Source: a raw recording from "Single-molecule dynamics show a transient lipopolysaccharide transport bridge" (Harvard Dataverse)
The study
The authors use single-molecule TIRF microscopy of bacteria (inferred to be live Escherichia coli) with one labelled subunit (LptA, B, C, D or E) of the machine that carries lipopolysaccharide (LPS) from the inner to the outer membrane, to study how the subunits move and how long their spots last.

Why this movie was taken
It is one of many recordings comparing cells treated with an inhibitor of LPS synthesis (LpxC inhibitor; compound, dose and duration unknown) with untreated controls. Treatment and subunit are inferred from file names. Grey is labelled LptB, the cytoplasmic ATPase of the inner-membrane complex; tag and dye are unknown. Only the cell side next to the coverslip is lit, and outlines are not shown. 150 frames, 0.50 s apart, 0 to 74.8 s: the start of a 200 s recording. No stimulus occurs during the movie. A spot-rich 30.7 µm square, 0.080 µm per pixel, lightly smoothed, static background subtracted, fixed contrast (brightest objects saturate), no bleach or drift correction. Spots may vanish by bleaching, blinking or leaving the lit zone; some may be dye on the glass. Brightness and spot counts cannot be compared between movies.

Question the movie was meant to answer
How do LptB spots behave, and how long do they last, when LPS synthesis is inhibited?

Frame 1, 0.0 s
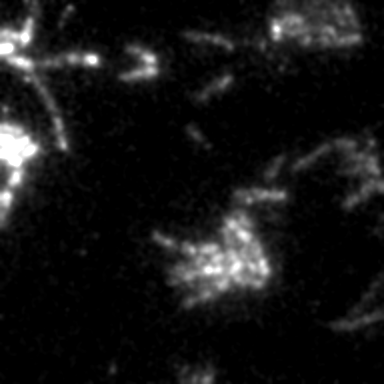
These bacteria, probably *E. coli*, are rods whose outer membrane needs a steady supply of LPS. In established models, LptB works as a pair of ATPases on the cytoplasmic face of the inner membrane. Its ATP cycle drives LptF and LptG to pull LPS out of that membrane, and LptC and a bridge of LptA pass it across the periplasm to LptD/E in the outer membrane. A complex joined to this bridge should be held nearly still, whereas an unbridged one could diffuse in the inner membrane. LpxC catalyses the first committed step of LPS synthesis, so inhibiting it should starve the machine of cargo. The movie asks whether LptB then stays in place or roams, and how long its spots last.

Treatment has already begun, so this is a starting point within the treated state. LptB is still abundant along the lit side of the cells, outlining single rods, a curved cell about 7 µm long and crowded clusters. Most signal forms continuous, uneven bands, with many molecules overlapping and few separable spots. A bright focus near the end of one rod could be several LptB complexes together, or a dye aggregate. One frame cannot show mobility, and the long cell cannot be attributed to the drug without a control.

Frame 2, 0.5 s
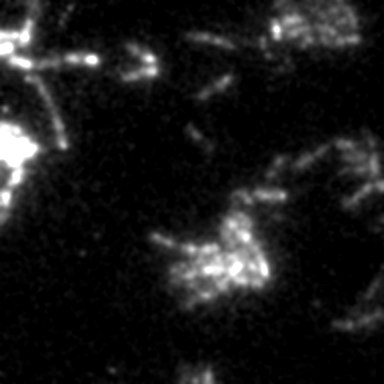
LptB keeps nearly the same layout across this half second, so the interval gives no firm evidence that it has moved. In the horizontal rod above the central cluster, the dip between a patch at one end and a brighter stretch along the other deepens, and two neighbouring foci at the edge of the cluster read more like one streak. These changes are about as large as the roughly 10% frame-to-frame flicker of a lone spot fixed outside the cells, so photon noise could explain them. The cells' positions are unchanged, and the overall brightening after the first frame is an illumination effect rather than LptB arriving.

Inner-membrane complexes with a diffusion coefficient near 0.1 µm²/s, a plausible value, would wander about 0.4 µm in half a second. Where many of them overlap, such motion could leave a band looking unchanged, so a stable pattern does not show that each LptB is still. No single molecule can be followed here.

The bright focus near the rod's end and several cluster foci persist. They could be bridged complexes, slow assemblies or dye aggregates; one interval cannot separate these.

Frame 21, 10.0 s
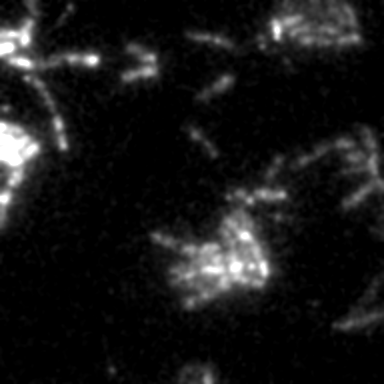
LptB keeps a stable overall layout in these cells for 10 s, and the clearest changes are abrupt gains or losses at single sites. At the outer end of the rod above the central cluster, a spot appears within about half a second at 5.0 s and stays to 10.0 s. An LptB complex may have arrived and been held, or a dark dye may have recovered. Where the two rods of the V-shaped pair meet, the upper rod's end loses about a fifth of its signal between 8.5 and 9.5 s, as expected if one or a few dyes bleach or a few complexes leave.

In the long curved cell, a patch about 2 µm from the far end weakens at 4–5 s and is strongest at 10.0 s, without leaving its place. The gap in the rod above the cluster also remains, so it is probably a boundary between neighbouring cells rather than LptB moving aside.

The focus near the rod's end and the brightest ones inside the central cluster barely shift, whereas free diffusion at 0.1 µm²/s would carry a complex about 1.4 µm along a cell. Bridged complexes could explain this, but so could aggregates, or crowded regions whose molecules exchange. The densest cells dim modestly, probably from bleaching, so fading alone does not mean LptB has left.

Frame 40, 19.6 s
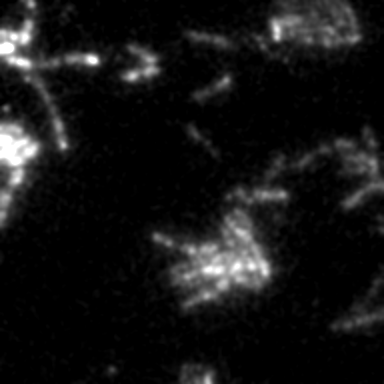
LptB brightens and fades at separate sites within cells that hold their positions, with little change in the overall layout. In the long curved cell, the patch about 2 µm from the far end weakens after 10 s but can still be made out at 19.6 s, and a spot at the very tip stays. A bead about 3 µm from the tip switches on at 16.6 s and off by 19.1 s. Its sharp start and finish in one place suit a complex held for about 2 s, or a dye blinking, better than a crowd drifting apart.

In the central cluster, not all of the bright foci hold. One in the upper arm drops by about a quarter at 11–12 s and its neighbour by about a fifth at 18 s, as bleaching or release of a few molecules would produce. In the V-shaped pair, the lower rod brightens sharply about 1 µm from its free end at 19.1 s. Bleaching cannot add signal, so molecules probably arrived or recovered from a dark state.

The focus near the rod's end has lasted almost 20 s, but saturation could hide partial loss or exchange, and an aggregate remains possible. The dense left-hand group has dimmed, as bleaching would predict.

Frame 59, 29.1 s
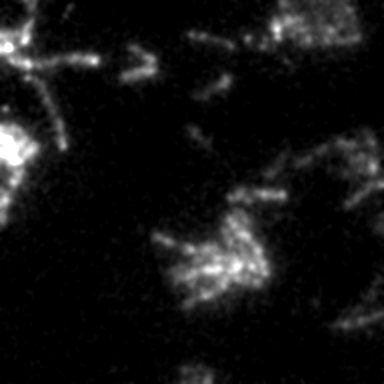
LptB loses one of its brightest concentrations, while signal elsewhere flashes and fades with no net build-up. A focus at the outer edge of the central cluster drops by about a quarter around 23.6 s and does not recover by 29.1 s. Loss this fast, without the neighbouring foci moving, fits a few held molecules bleaching or leaving together better than slow dispersal.

In the V-shaped pair, the lower rod's free end loses its bright patch by about 22 s and flashes for one frame at 24.1 s, peaking where it did at 19.1 s. The brightening there was therefore brief; complexes pausing repeatedly at one place, or a blinking dye, would both fit. The spot at the tip of the long curved cell holds until about 28 s and then begins to dim.

The focus near the rod's end is dimmer at 29.1 s, but only in that frame, so flicker is the simplest reading.

A lone spot outside any visible cell keeps its brightness to 27.1 s and vanishes in one step by 28.1 s. It is probably dye on the glass, and a reminder that a spot's lifetime can report dye loss rather than LptB unbinding.

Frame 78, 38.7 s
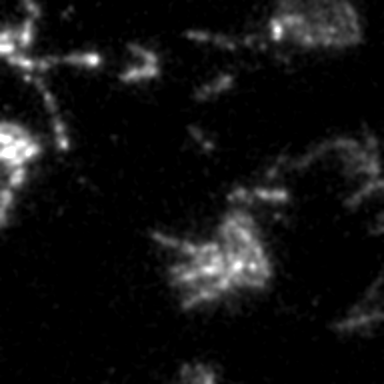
LptB is held at some sites for several seconds and appears or disappears abruptly at others. The focus near the rod's end is bright again by 30.6 s and through to 38.7 s. Bleaching alone cannot restore signal, so molecules returned from a dark state, arrived or re-entered the lit zone; noise may also have deepened the dip. Bridged complexes or an aggregate remain possible.

In the long curved cell, a spot about 4 µm from the far tip stands out by 32.1 s and stays within roughly 0.3 µm until 38.7 s. A lone complex diffusing freely at 0.1 µm²/s would typically wander over 1 µm, so some LptB is probably held there. That need not mean a bridge: TonB, another inner-membrane protein of *E. coli*, stays within about 0.27 µm of its starting place (PMC5147803). The tip spot drops at 31.6 s and returns at 33.6 s in the same place, so blinking is a likely cause.

A bead in the middle of the rod brightens and fades between about 32 and 35 s, more than noise would allow. A lone spot beside the dense left-hand group is lost within about 1 s at 33.6 s, probably dye bleaching, and the group itself continues to dim.

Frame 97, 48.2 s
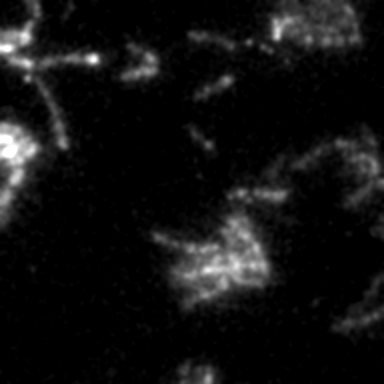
LptB in the long curved cell loses its local concentrations and spreads into a more even band, so what looked held there was temporary. The spot about 4 µm from the far tip can be followed near its earlier position until about 46.2 s and is gone at 46.7 s, after roughly 14 s. A bridge coming apart could free a complex this way, but bleaching would look the same. The tip spot drops by about a quarter in a single frame at 44.7 s, close to the level of its earlier dips, and stays low; one or a few dyes switching off explains this more simply than a slow exit. A bead about 3 µm from the tip also flashes for about 1 s at 44.2 s.

The remaining band could be many molecules moving within each exposure, or many still ones too close to resolve.

In the central cluster, two neighbouring foci stand out less at 48.2 s, though their signal falls only slightly. The lower V-shaped rod's free end brightens briefly around 43 s.

Two concentrations do stay put: the focus near the rod's end, now followed for 48 s, and a small spot beside the curved cell's upper end. Their persistence still cannot distinguish bridged LptB from aggregated dye.

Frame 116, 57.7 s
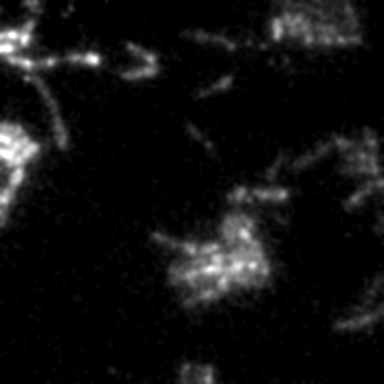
LptB loses bright patches abruptly in two short isolated rods. One loses its bright end at 51.7 s, falling by about 40%, and the other loses a patch at about 56.5 s, falling by nearly half. With so few molecules, bleaching or release of only a few would produce such steps, whereas gradual dispersal should look slower.

The long curved cell keeps a mostly even band, and the one concentration that forms there is brief. A spot about 3 µm from the far tip builds from 48.7 s, is clear at 51.2 s and is gone by 51.7 s, lasting about 3 s. It lies where a bead flashed at 44.2 s, so the same held complex or blinking dye may have returned, although another LptB pausing there would fit. The tip spot, still distinct at 56.2 s, drops again and blurs into the band at 57.7 s, so the pole is not a permanent anchor.

The focus near the rod's end persists to almost 58 s while the band beside it alternates between smooth and beaded, with a sharp flash at 50.7 s, so retention there is local. The small spot beside the curved cell's upper end also stays put, without fading beyond its usual flicker.

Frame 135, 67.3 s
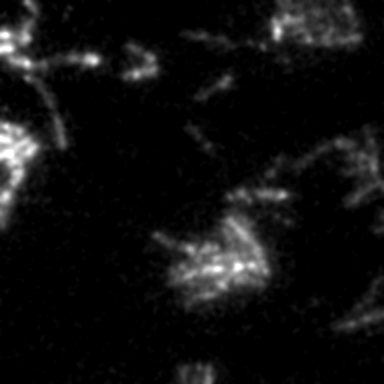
LptB signal along the middle of one rod comes and goes, while the focus near that rod's end outlasts its surroundings. A bead partway along the rod is present at 57.7 s, merges into a continuous band at 59.2 s, reappears at 60.7 s and is gone by 62.2 s. Over the movie so far, this stretch fluctuates more than a stationary spot does, so complexes moving through or dyes blinking are probably at work. It then stays dim to 67.3 s. Bleaching, or LptB moving elsewhere, could leave it depleted; the focus, now followed for 67 s, shows only a slow decline, though saturation could hide some loss. Bridged complexes and aggregated dye both still fit.

In the central cluster, a focus in the upper arm gives way to a streak, and by 67.3 s LptB forms a fairly continuous line along that edge. Mobile complexes spreading along one rod could explain this, although fading neighbours may make the rod easier to see.

The long curved cell keeps a mostly smooth band without a lasting tip spot, weakening the case for a stable polar anchor. The small spot beside its upper end persists.

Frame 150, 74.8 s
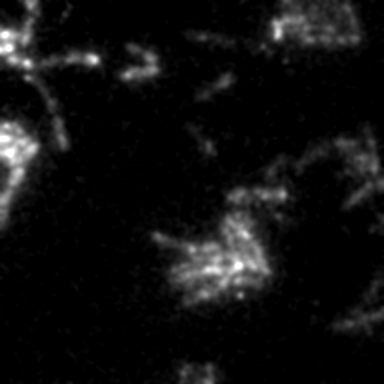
LptB in the lower rod of the V-shaped pair gives the movie's best hint of movement. A spot is clear at 71.8–73.3 s, and the brightest point then lies nearer the free end in each successive frame, about 0.6 µm away by 74.8 s. A single complex diffusing at about 0.1 µm²/s could do this, although it dims on the way and different molecules lighting up in turn would look similar.

In the rod carrying the long-lived focus, the dim middle stretch fills in by 69.8 s and a bead shows farther from the focus at 70.8–71.8 s. The depletion was therefore temporary, so bleaching cannot be the whole explanation; mobile complexes moving back in, or dyes recovering, would fit. A new spot also appears at the lower edge of the central cluster at 73.8 s and brightens to 74.8 s, too late to tell arrival from blinking. Elsewhere the layout is largely unchanged, with no sign of progressive assembly across the cells.

The focus near the rod's end and the small spot beside the curved cell persist. Some signal is thus locally retained for nearly 75 s, but this cannot establish LptB's binding lifetime, whether bridges hold it, or an effect of LPS depletion.

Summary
In established models, LptB's ATP cycle drives LptF/G to extract LPS from the inner membrane and send it along an LptA bridge to LptD/E. Here LPS synthesis is probably inhibited from the start, so the movie shows fluctuations within a treated state, not a response. Cells hold their positions, and the overall LptB layout hardly changes. Most of the half-second flicker is no larger than that of a fixed spot outside the cells. Real changes are local and often abrupt: a spot appears at one rod's end at 5.0 s and stays, a cluster-edge focus drops around 23.6 s, the long curved cell's tip spot drops at 44.7 s, and two short rods lose patches at 51.7 and about 56.5 s. Dye loss or release of a few held molecules could cause the losses. Signal along one rod's middle and the V-shaped pair's lower rod fluctuates more, perhaps from moving complexes. A focus near one rod's end and a small spot beside the curved cell persist to 74.8 s. Cell signal falls by about 30% overall, probably through bleaching. LptB shows no progressive assembly or dispersal.

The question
Partly. During inhibition, most LptB forms smooth bands in which single molecules cannot be resolved, with a few spots lasting from about 3 s (48.7–51.2 s) through 14 s (about 32–46 s) to at least 74.8 s. These are not binding lifetimes: overlap, exchange or recovery can sustain a focus, and bleaching or blinking can end one.

The untreated recordings look different. LptB there forms discrete spots that may hold for seconds to tens of seconds and then shift or vanish. The pattern 50 s later resembles the first only weakly (correlation 0.36 in both untreated recordings, against 0.69–0.88 in four treated ones). In other work, LpxC inhibition leads to degradation of LptA and LptD, suggesting that the machine comes apart (PMC8727689). Loss of discrete, slow spots would fit LptB released from bridges and moving too fast to resolve. Differences in label density, exposure or how cells lie could also contribute, and densely packed still LptB would look similar, so release is a favoured reading, not a measurement. Whether the few retained signals are bridged complexes or aggregates is unknown.

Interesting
Several long-lived signals lie at or beside cell ends, including the spot that arrives at 5.0 s, but others sit inside the central cluster. Poles might collect inactive complexes or misfolded, tagged LptB. Confidence is low: few sites, possible aggregates. Photobleach one focus to test exchange, and co-image LptC and an aggregate marker such as IbpA.

The curved cell is about 7 µm long, but its LptB band often dips about 2.8 µm from the far tip, and the far part is brighter. It may be two cells end to end rather than one filament. In another study, LpxC inhibitors made *E. coli* shorter and wider (PMC10998244), so the length should not be credited to the drug. Membrane and FtsZ labels in matched treated and untreated cells would distinguish these.

Loss often comes in one step, and the curved cell's tip spot dips at 31.6 s to about the level it falls to at 44.7 s. One or a few dyes may therefore make up such spots; I hold this with moderate confidence. Counting bleaching steps against single dyes on the glass, at a lower label density, would tell.

